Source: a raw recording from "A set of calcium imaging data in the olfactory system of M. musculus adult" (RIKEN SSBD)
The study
In vivo two-photon GCaMP imaging (Olympus FV1000) of the adult mouse olfactory system, from sensory neurons to mitral/tufted cells, comparing activity during nasal airflow and during odors at several dilutions.

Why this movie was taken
It is one of repeated trials of the same field (posterior3) at airflow rates 50, 100 and 200; this is rate 200 (probably mL/min), trial 1. It was not chosen for what it shows. It films olfactory sensory neuron axon terminals in glomeruli of the olfactory bulb; the GCaMP variant is not recorded. Both panels show the same 509 x 509 µm field, 1.99 µm per pixel. Left: fluorescence in gray, fixed contrast. Right: dF/F against the mean of 0-9 s; black no change, red +12%, yellow +32%, white +60% or more, blue -10%, cyan -20%. There are 104 frames, 0.429 s apart, 0.0 to 44.2 s, as a 3-frame running mean. Stimulus times are not recorded; onset near 13 s is only inferred from sampled trials, and the end is unknown. Motion and bleaching are uncorrected, detector offset is not subtracted, and sniffs cannot be resolved; fast flicker or banding may be aliasing.

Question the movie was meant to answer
Does the calcium signal in these axon terminals change during nasal airflow, and if so where, when and in which direction?

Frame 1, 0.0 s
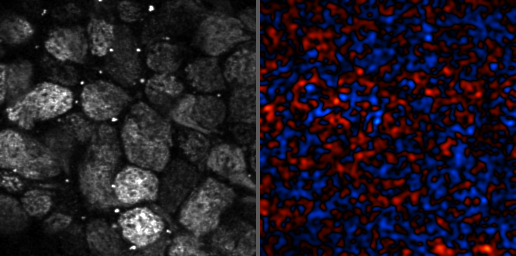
Olfactory sensory neuron axons fill the glomeruli here, rounded territories mostly about 60-100 µm across. In the mouse bulb, each glomerulus gathers axons from neurons expressing the same odorant receptor, so each is one input channel. Spikes from the nose open presynaptic calcium channels, GCaMP brightens, and the terminals release glutamate onto mitral/tufted and juxtaglomerular cells, while GABA-B and D2 receptors on the terminals can restrain that calcium entry. The dark seams between glomeruli probably hold unlabelled periglomerular cells and glia, and tapering strands joining some glomeruli look like incoming axon bundles.

The experiment asks whether airflow alone changes this input. Sensory neurons are known from other work to respond to mechanical pressure as well as odorants, so flow could excite particular channels, although trace odors in the air could do the same.

The terminals now appear to be at rest. Small positive and negative dF/F patches are interspersed and follow no glomerular outlines, as expected from photon noise around baseline; slightly stronger positive spots in the glomeruli along one edge are too isolated to call a response. Steady brightness differs severalfold between glomeruli, which may reflect GCaMP level, axon density, depth or resting calcium, and does not by itself rank their activity.

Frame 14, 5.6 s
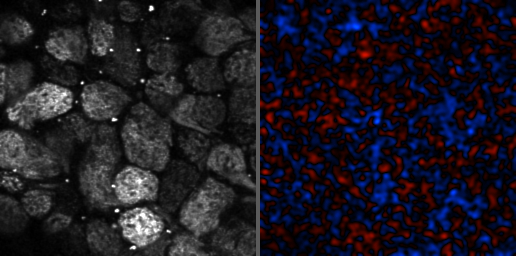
The axon terminals stay at their resting calcium level through these 5.6 s. No glomerulus brightens or dims as a unit, and the weak positive and negative dF/F patches rearrange within about a second without following glomerular borders. The stronger spots in the edge glomeruli at the start fade within the first couple of seconds, so they were not the beginning of a sustained response.

Rest here need not mean silence. Sensory neurons are known from other work to fire spontaneously, at rates that depend on their receptor, and breathing can drive them rhythmically. Steady input of this kind would be absorbed into the 0-9 s reference, and sniff-locked calcium would be smeared by averaging over three frames. What the interval does show is that no channel makes a large, lasting shift before the probable airflow onset. A later change that fills a glomerulus and persists would therefore stand out against this background.

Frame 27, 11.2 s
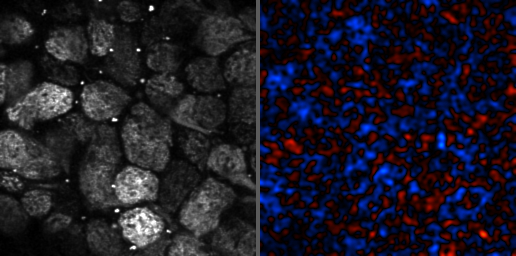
The sensory axon terminals remain near resting calcium through 11.2 s, with no glomerulus making a clear, sustained shift before the probable airflow onset near 13 s. Glomerular brightness is essentially unchanged, and most of the weak positive and negative dF/F patches still change sign or place within about a second.

The large glomerulus in the lower right carries a patchy, weak negative signal from 8.6 to 11.2 s, after a mildly positive moment in its upper part at 7.3 s. Averaged over the whole glomerulus this is only about 2-3%, and the elongated central, left-edge and lower-left glomeruli slip by a similar amount in the same seconds. A dip this small and this widely shared points to a slight baseline or tissue shift more than to a fall in one channel's spontaneous or breathing-driven input. It also sets the size of change, roughly 3%, that cannot be read as biology here.

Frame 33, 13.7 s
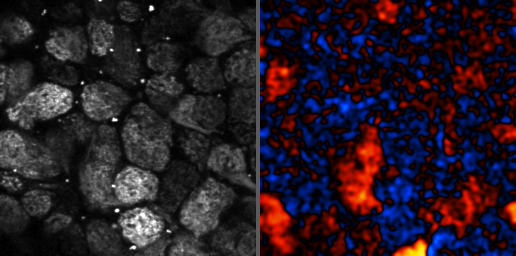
The sensory axons of selected glomeruli now take in calcium: this is the first response that fills glomerular outlines. The dim lower-left glomerulus begins to rise at 13.3 s. By 13.7 s it and the elongated central glomerulus are up by about 10%, glomeruli at the left and upper margins have risen about as much, one at the lower right margin is near 20%, and a territory at the lower edge rises most, to nearly 30%. Three-frame averaging blurs every onset alike, and the lower-left channel also leads in repeat trials of this field, so its neurons probably respond sooner or at lower drive.

The timing fits the inferred airflow onset. Probably a burst of spikes arrives from the nose, opening presynaptic calcium channels and raising glutamate release, but mechanical force and trace odors remain indistinguishable.

The brightest glomeruli do not join, and some are 3-4% negative, too close to earlier flicker to call suppression. This selectivity argues against general brightening or focus drift. The large lower-right glomerulus turns mildly positive, at about 6%.

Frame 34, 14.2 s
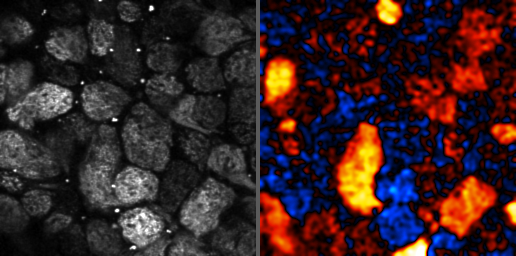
The responding channels strengthen together, as continued firing in their sensory neurons probably drives calcium entry faster than the terminals clear it. In about 0.4 s, the elongated central glomerulus climbs from about 10% to 27%, the left- and upper-edge glomeruli reach 30-35%, and the lower-edge territory passes 50%, with parts beyond 60%. The large lower-right glomerulus goes from patchy to filled, at about 18%, and weaker rises near 10% appear at upper right. The lower-left channel barely increases further, so its response may be levelling off sooner.

Input also seems to fall elsewhere: two bright glomeruli beside and below the elongated one now dim by about 6-7% across most of their area, strengthening the weak dip at 13.7 s. Lower spontaneous firing, or presynaptic inhibition through GABA-B or D2 receptors, could cause this. A sideways shift would mainly produce paired edges, but a focus change remains possible, so persistence is the test.

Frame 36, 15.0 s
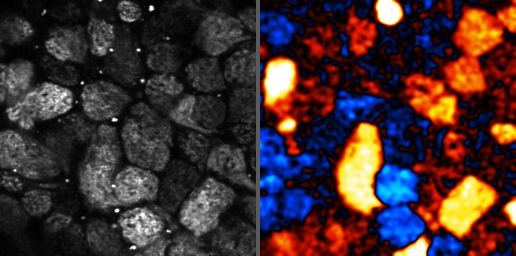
The sensory axon channels now follow separate time courses. Calcium in the elongated central glomerulus reaches about 45%, nearly all of it by 14.6 s, so entry and clearance may be nearing balance. The left- and upper-edge glomeruli reach or exceed 60%, while the large lower-right one rises to about 39%. Several upper-right glomeruli fill in at roughly 17-30%, rising in step with the elongated one, so these channels are driven more weakly, not later. The glomerulus at the upper-right corner is the slow one, at only about 22% and still climbing steeply. A narrow upper-left glomerulus fills at about 11%.

The lower-left channel falls by 14.6 s and is about 8% below baseline at 15.0 s. Its excitation was brief; adaptation, presynaptic inhibition or a concurrent loss of drive could end such a burst.

The two bright glomeruli beside and below the elongated one stay dim, about 15% and 11% down throughout their outlines, and weaker dips spread on the left. Persistence with glomerular borders favours a real fall in terminal calcium, but whether firing fell or local GABA or dopamine restrained calcium entry is unresolved.

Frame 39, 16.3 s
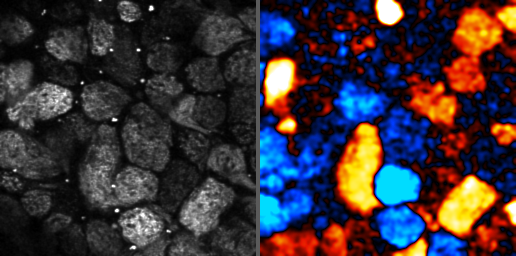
Sensory input now diverges further: suppressed channels keep losing terminal calcium while several excited ones pass their peak. The bright glomerulus beside the elongated one falls steadily from about 15% to about 26% below baseline, passing the display floor by 15.9 s. The one below it deepens from 11% to 15% down, the glomeruli above the elongated one and at the upper-left corner reach 12-13%, and the large oval one between them dips weakly.

This gradual, graded fall is what clearance plus slow GCaMP unbinding would give if tonic firing dropped, though presynaptic inhibition would look similar. It also implies appreciable resting calcium in these terminals. Borders stay fixed, making sideways motion unlikely.

The lower-left channel drops past 20% below baseline, so its brief rise was followed by real suppression, not just adaptation back to rest. The elongated glomerulus eases to about 34%, and the lower-edge territory loses nearly half its peak, probably through receptor adaptation or feedback inhibition. Raw fluorescence shows the left-edge glomerulus starting down as well, while the upper-edge one is still near its maximum and the slow upper-right-corner one climbs to about 38%.

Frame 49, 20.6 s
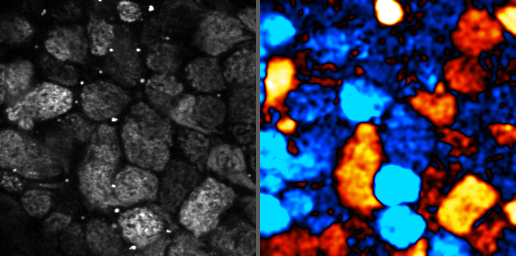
Suppression deepens and spreads as most excitation adapts. The glomerulus below the elongated one falls from about 15% to 24% below baseline, mostly by 18.9 s, and the one above it and one at the upper-left corner reach a similar depth. Raw fluorescence shows the first suppressed glomerulus, beyond the display floor, sinking more slowly from about 26% to 35% below.

This decline lasts too long for a single step in firing followed by clearance and GCaMP unbinding; spontaneous drive or calcium entry is probably still falling. In other work, presynaptic inhibition of these axons is largely intraglomerular [PMC7335155], so channels with no prior excitation more likely lose firing in the nose, although short-axon cells do link glomeruli [PMC7304284].

Among excited channels, the left-edge glomerulus returns to about 43%, the elongated one eases to 24% and the upper-right group to about 8-19%, while the lower-right one declines only to 32%. The upper-right-corner glomerulus does not adapt at all but rises to about 45%. Such unequal courses suggest channel-specific adaptation. The narrow upper-left glomerulus crosses from weak excitation to about 6% below baseline. A weak negative shift across other territories may be bleaching or focus drift, adding a few percent to these falls.

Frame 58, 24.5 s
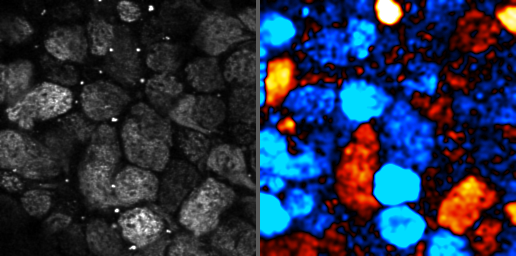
Excitatory input to most sensory axons is withdrawing, steeply from about 23.6 s. From 20.6 to 23.2 s the elongated glomerulus eases only from about 24% to 18% and the lower-right one stays near 30%. By 24.5 s they are at roughly 12% and 18%, while the upper-right group falls to about 1-5% and breaks into patches.

A faster fall shared by channels with different earlier time courses suggests that a common drive has dropped, perhaps because airflow ended near 23.6-24 s, some ten seconds after onset, with terminals then clearing calcium. The upper-edge glomerulus has also turned down in raw fluorescence, though still above 60%. The upper-right-corner one alone keeps its level, near 45%, so its input or clearance is slower.

Suppression bottoms out at the same moment: the bright glomerulus beside the elongated one turns from about 38% below baseline to 34%, and the one below it starts upward, centre first. The narrow upper-left glomerulus does the opposite, sinking from about 10% to 17% below baseline, as if residual excitation had been masking suppression that lasts longer. Bleaching cannot explain turns in both directions at once.

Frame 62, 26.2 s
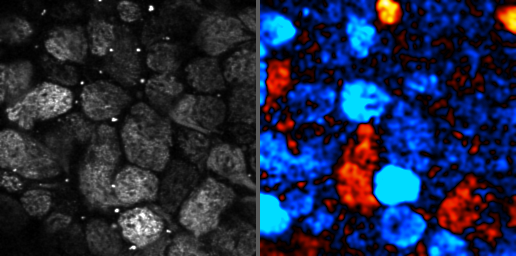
Both halves of the response now relax together, as expected if the airflow-driven change in firing has ended and the axon terminals are returning to tonic input. The large lower-right glomerulus falls from about 18% to 7%, mostly by 25.3 s, and the left-edge one from nearly 30% to about 9%. The upper-edge glomerulus drops back into range at about 31%, and the upper-right-corner one finally gives way, from 47% to 27%, a second later than the rest. The elongated glomerulus, already near 12%, settles at about 10%, suggesting slower clearance or some persisting drive.

Meanwhile the suppressed glomerulus below it recovers from about 22% to 11% below baseline, centre first. Raw fluorescence shows the first suppressed and lower-left channels recovering too, to about 27% and 30% below, although both remain past the display floor; the glomerulus above and the upper-left-corner one start about a second later. The narrow upper-left glomerulus reaches its lowest point only now, nearly 20% below baseline at 25.3 s, an after-response that follows the end of excitation. Opposite, glomerulus-bound changes argue against bleaching or focus drift as the main cause. The upper-right group ends faintly negative, but so do quiet neighbours, so this is not clear undershoot.

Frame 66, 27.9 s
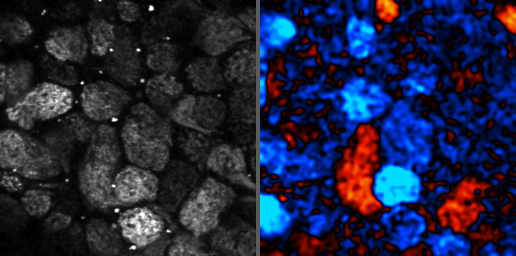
Tonic calcium keeps returning to the suppressed axon terminals. The first suppressed glomerulus climbs from about 27% to 21% below baseline, showing its first interior patches above the display floor from about 27.5 s, and the lower-left channel from about 30% to 24%. The glomerulus above the elongated one recovers to roughly 15% below baseline, and the one below it to about 6%, its core slightly ahead of its rim. Core and rim axons may regain input differently, though slight tissue movement could also leave a rim. The narrow upper-left glomerulus begins to recover as well, to about 13% below.

Excited channels no longer relax together. The upper-edge glomerulus falls to roughly 18%, the upper-right-corner one to 20%, and the left-edge one almost to baseline, but the elongated and lower-right glomeruli hold near 11% and 8%. Clearance alone should have lowered these two further, so their neurons probably keep some afterdischarge or residual stimulus. Quiet territories barely shift, so shared drift can mask little of that decay.

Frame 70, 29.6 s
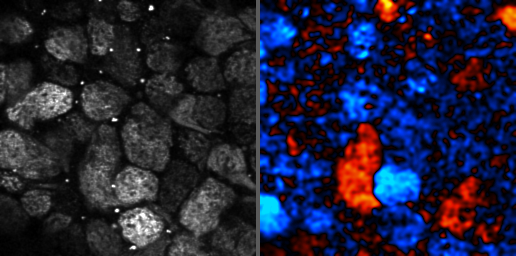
Tonic calcium keeps returning to the suppressed axon terminals, each at its own pace. The bright glomerulus beside the elongated one rises fully clear of the display floor from about 28.8 s and reaches roughly 16% below baseline. The one above the elongated glomerulus and the upper-left-corner one recover to around 10% below, while the large oval one nears 5%. The lower-left channel is still about 20% down. Such staggered recovery suggests spontaneous firing resumes at channel-specific rates, though presynaptic disinhibition could contribute.

The glomerulus below the elongated one stays about 5% down and loses its core-rim contrast, so that pattern probably did not mark two axon populations.

The elongated glomerulus stops decaying at about 12-13%, while the lower-right one holds at 6-7%. Persistent firing or residual stimulus fits better than slow clearance; the change of a percent or two is within the noise. A faint positive signal of about 4% at upper right is similarly uncertain.

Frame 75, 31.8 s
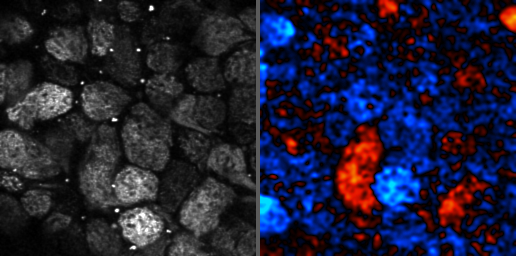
Suppressed sensory axons keep regaining tonic calcium. The lower-left channel, among the most deeply suppressed, continues its steady climb and now comes clear of the display floor, from about 20% to 15% below baseline. The bright glomerulus beside the elongated one recovers from about 16% to 12% below, gradually and unevenly across its interior, and the one above the elongated glomerulus also moves closer to baseline. Quiet territories change less, so shared drift cannot explain all of this. Spontaneous firing is probably resuming over seconds, although relief of presynaptic inhibition could look the same. The upper-left-corner channel stays about 12% down, so recovery remains channel-specific.

Residual excitation is also uneven. The upper-edge glomerulus falls from about 17% to 9%, while the elongated and lower-right ones stay near 10% and 4%, losing only a percent or two. The upper-right-corner glomerulus rebounds to about 25% near 30.5 s before easing to 18%, so low-level drive in that channel fluctuates. A faint, patchy positive signal in a small glomerulus above the lower-right one, from about 31.3 s, is too weak and recent to call renewed input.

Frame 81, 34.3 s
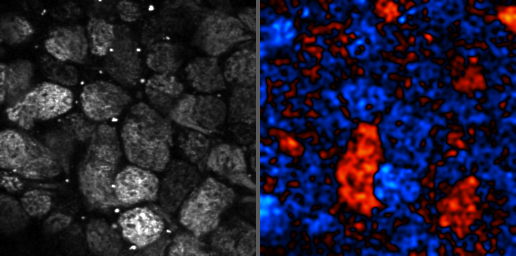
Tonic calcium continues to return to the suppressed axon terminals, while the remaining excitation barely changes. The bright glomerulus beside the elongated one recovers from roughly 12% to 8% below baseline, gradually and unevenly across its interior. The lower-left and upper-left-corner channels also climb, to about 10% below. With no abrupt step, spontaneous firing is probably rebuilding over seconds, though fading presynaptic inhibition would look much the same.

The elongated and lower-right glomeruli stay near 11% and 6%, about ten seconds after the probable end of airflow. Calcium clearance should be far faster than that, so low-level firing or a lingering stimulus remains likely; quiet territories are slightly negative, so upward drift is not what holds these two up.

The faint positive signal at upper right has lasted and now roughly fills one glomerulus at about 4%, so it is probably more than flicker, though too small to call renewed input. The small glomerulus above the lower-right one breaks into patches, giving no support for renewed input there.

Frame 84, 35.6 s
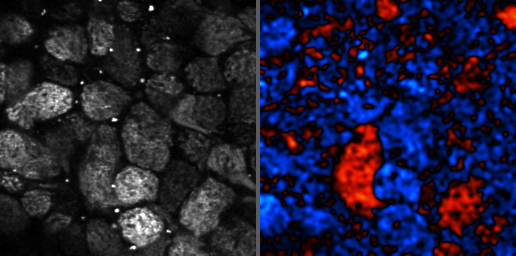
The axon terminals have settled into a slow late phase, with recovery of tonic calcium nearly stalled in most channels and residual excitation fading only slightly. The bright glomerulus beside the elongated one gains at most a percent or two, to about 7% below baseline, and the lower-left channel stays about 10% down; the upper-left-corner one improves to about 6%. The glomerulus below the elongated one turns more uniformly negative again, to roughly 5%, but the large oval one and other weakly responding territories also dip slightly, so small downward drift explains this better than renewed suppression.

The elongated and lower-right glomeruli hold near 10% and 5%. Because the shared shift is not upward here, drift is unlikely to be hiding decay in this interval, which modestly favours continuing low-level firing or lingering stimulus. The upper-right-corner glomerulus eases from about 17% to 13%.

The faint upper-right signal breaks into weaker patches, near 2%, so it no longer supports sustained renewed input.

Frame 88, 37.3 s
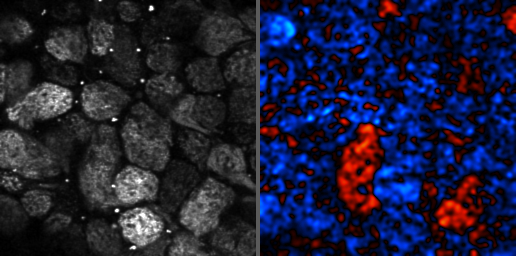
The axon terminals remain in the slow late phase, with residual excitation slipping a little and suppression recovering in some channels but not others. The elongated glomerulus eases from about 10% to 7% and develops small gaps, mainly in its lower part, while the lower-right one keeps roughly 8% in its lower part but thins to 3% above. Such slow, uneven loss fits waning low-level firing better than calcium clearance, though a change of a percent or two is near the noise.

The glomerulus below the elongated one moves only slightly toward baseline, so its earlier small dip stays ambiguous, while the lower-left channel improves to about 7% below. The bright glomerulus beside the elongated one stays about 6-7% down, lowest in its lower half, so its tonic calcium has stopped recovering for now.

The upper-left-corner channel reverses, deepening from about 6% to 11% below baseline, progressively from about 36.5 s. Its spontaneous input may be fluctuating, but local tissue movement could also do this, so persistence is needed before calling it renewed suppression.

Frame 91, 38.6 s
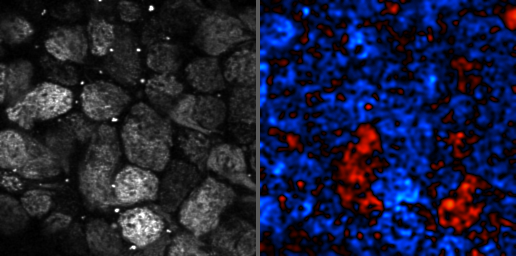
Residual excitation is fading slowly in some sensory axon channels. The elongated glomerulus slips from about 7% to 5%, mostly in its middle and lower parts, and a small upper-edge territory drops from about 7% nearly to baseline. The lower-right and upper-right-corner glomeruli change by no more than a percent, staying near 5% and 9%. The elongated channel's low-level firing or lingering stimulus may be waning sooner, but the difference is small.

The bright glomerulus beside the elongated one slips by only about a percent, to roughly 8% below baseline, with its lower half near 11%. The large oval one, the glomerulus below and the field as a whole also become slightly more negative, so a focus or baseline shift could account for this, including some of the elongated channel's loss. Renewed suppression is not established.

The upper-left-corner channel returns to about 7% down, so its deepening at 37.3 s was transient and gives no support for renewed suppression.

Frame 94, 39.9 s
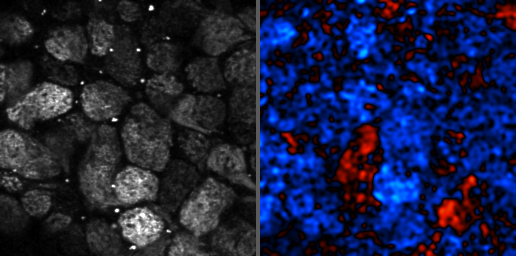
Residual excitation drifts down a little further, but much of the change is shared by the field. The elongated glomerulus keeps about 7% in its upper part and thins to 2-4% below. The lower-right one holds near 8% in its lower corner while its upper part approaches baseline, and the upper-right-corner channel eases from about 9% to 6%. Waning afterdischarge or lingering stimulus fits, though axons sharing one receptor should fade similarly, so the patchiness probably owes much to noise near baseline or slight tissue movement.

The bright glomerulus beside the elongated one slips from about 8% to 10% below baseline and fills its outline from 39.5 s. The large oval glomerulus, the one above the elongated one and a broad one at the left edge lose 2-3% over the same interval, and the glomerulus below does not clearly recover. A shared focus or baseline shift therefore explains most of this dip, and a specific fall in this channel's tonic firing or calcium entry is not supported.

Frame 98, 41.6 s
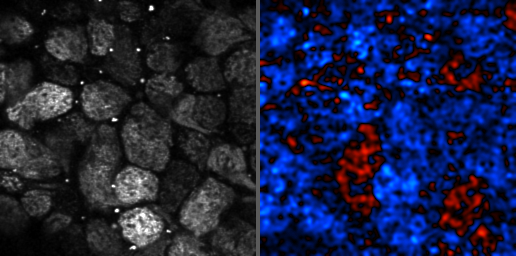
The sensory axons stay in their slow late phase, with only small signal shifts within and between glomeruli. In the lower-right glomerulus, the 8% focus in its lower corner fades by 40.8 s and the upper part then fills in slightly, leaving a patchy signal of about 3% across the outline. The elongated glomerulus also averages only about 3%, with its upper part highest. Axons sharing one receptor should not trade activity this way, so noise or slight tissue movement is the likelier cause. Any residual drive in both channels is now weak.

The bright glomerulus beside the elongated one sinks to about 11% below baseline at 40.8-41.2 s, then eases to about 8%. The elongated and lower-right glomeruli reach their own low points at about the same moment and lift with it, so the dip was partly a field-wide fluctuation rather than lasting renewed suppression. A faint positive signal of about 1% at upper right is no larger than noise. A small territory just beyond the lower-right glomerulus begins to brighten, to about 5%, probably reporting a neighbouring channel.

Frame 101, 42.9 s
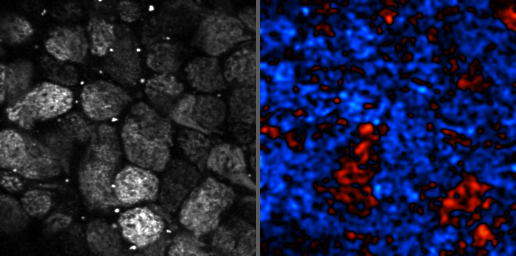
The sensory axons near the end of the recording still have not fully returned to rest, but the bright glomerulus beside the elongated one comes closer. It recovers from about 8% to 4-5% below baseline by 42.5 s, leaving a narrow negative strip against its neighbour. Spontaneous firing may be creeping back, though a strip along a shared border also fits slight tissue movement, and the elongated glomerulus lifts and falls back with it.

The elongated glomerulus fills in to about 5% at 42.1-42.5 s, then thins again to 3%. The lower-right one stays near 3%, mainly in its upper part, and the upper-right-corner channel near 7%. Weak afterdischarge or lingering stimulus remains plausible, with no new decline. The small territory just beyond the lower-right glomerulus strengthens to about 9%; it is separate from the corner that faded earlier, so it probably reports a neighbouring channel. The faint upper-right signal stays within noise, giving no case for renewed input.

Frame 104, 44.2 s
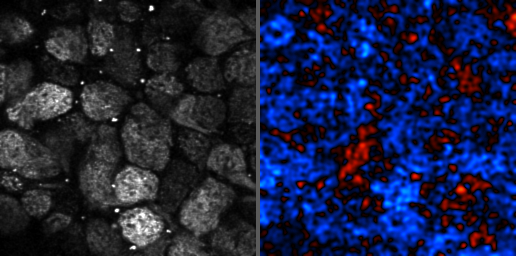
The sensory axons end the recording close to rest but not fully there: residual excitation weakens a little and suppressed channels dip again. The bright glomerulus beside the elongated one returns from about 5% to 8% below baseline, filling most of its outline from 43.8 s, and the glomerulus below it slips from 4% to 8% alongside. A recovery that reverses within two seconds was another fluctuation rather than returning tonic firing. A positive spot at the upper edge appears with the dip, which hints at slight tissue movement, although spontaneous input may also waver.

The lower-right glomerulus breaks into patches that average to baseline, and the elongated one keeps about 5% only in its upper part. Low-level afterdischarge or lingering stimulus may be waning, but similar thinning reversed before, and the whole field sits about 3% below its starting level.

Overall, terminal calcium rose in some channels and fell in others, beginning near the inferred airflow onset, and most of each change relaxed afterward. This one trial cannot separate mechanical drive from trace odor, or reduced firing from presynaptic inhibition.

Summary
Each glomerulus collects sensory axons that, in the mouse, share one odorant receptor. Spikes from the nose bring calcium into their terminals, brightening GCaMP and driving glutamate release. Until about 13 s the terminals stayed near resting calcium. From 13.3-13.7 s selected glomeruli brightened as units; by 15.0 s the elongated central one was up about 45% and several at the field edges reached or exceeded 60%, while the upper-right-corner one rose more slowly. Other channels lost calcium from about 14 s, the deepest falling roughly 35-38% below baseline by 23 s. Most excitation meanwhile declined at channel-specific rates, probably through adaptation. From about 23.6 s, some ten seconds after onset, most excited channels fell faster and suppressed ones began recovering, suggesting that airflow had ended. Recovery ran at different rates: the bright glomerulus beside the elongated one was still about 21% down at 27.9 s. By 37.3 s suppression had mostly relaxed, while the elongated and lower-right channels kept about 7% and 6%. At 44.2 s only weak, patchy changes remained, over a field about 3% below its start.

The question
Yes, terminal calcium changes, in both directions and in selected glomeruli. The 0.0 s frame shows no glomerular pattern. The 15.0 s frame shows increases filling the elongated, lower-right, left-edge, upper-edge and upper-right glomeruli, and decreases filling those beside and below the elongated one. The 27.9 s frame shows shrinking excitation with suppression still present, and 37.3 and 44.2 s show incomplete return to baseline.

The movie answers where and in which direction clearly, but when only partly, because stimulus times are inferred. Two repeats at rate 200 show the same pattern, and in single trials at 100 and 50 the elongated glomerulus peaks lower, at about 38% and 21%, so the response follows flow rate. There is still no zero-flow or filtered-air control, and uncorrected drift blurs late changes of a few percent.

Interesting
1. Calcium fell below baseline in whole glomeruli and deepened over seconds. The fall is well supported, and the bright glomerulus beside the elongated one was suppressed at every rate examined; its cause is not known. It could be reduced spontaneous firing or presynaptic inhibition. Blocking GABA-B and D2 receptors locally, or recording from receptor-identified sensory neurons under flow, would separate these.

2. Two channels change sign. The lower-left one rose briefly at 13.3-14.2 s, then stayed suppressed past 30 s. It does so in the repeats at 200, but stays slightly positive at 100 and strongly positive at 50, so stronger flow seems to turn excitation into suppression. A narrow upper-left glomerulus rose to about 11% at 15.0 s, dipped during flow, and fell furthest, to nearly 20% below baseline, at 25.3 s, after excitation had ended elsewhere; the repeats agree. One channel may thus receive overlapping excitation and longer-lasting suppression. I am confident of both time courses, less of the mechanism. More trials per rate and known valve times would test it.

3. Residual signal did not follow peak size: the left-edge glomerulus passed 60% yet was near baseline by 27.9 s, while the elongated and lower-right ones, with lower peaks, held about 10% and 6% past 34 s. Both repeats at 200 show the same order, and the residue is small at 100 and 50. This could reflect afterdischarge or lingering odorant. I am fairly sure of the difference, not its cause. Filtered air, varied flow durations and motion correction would help.

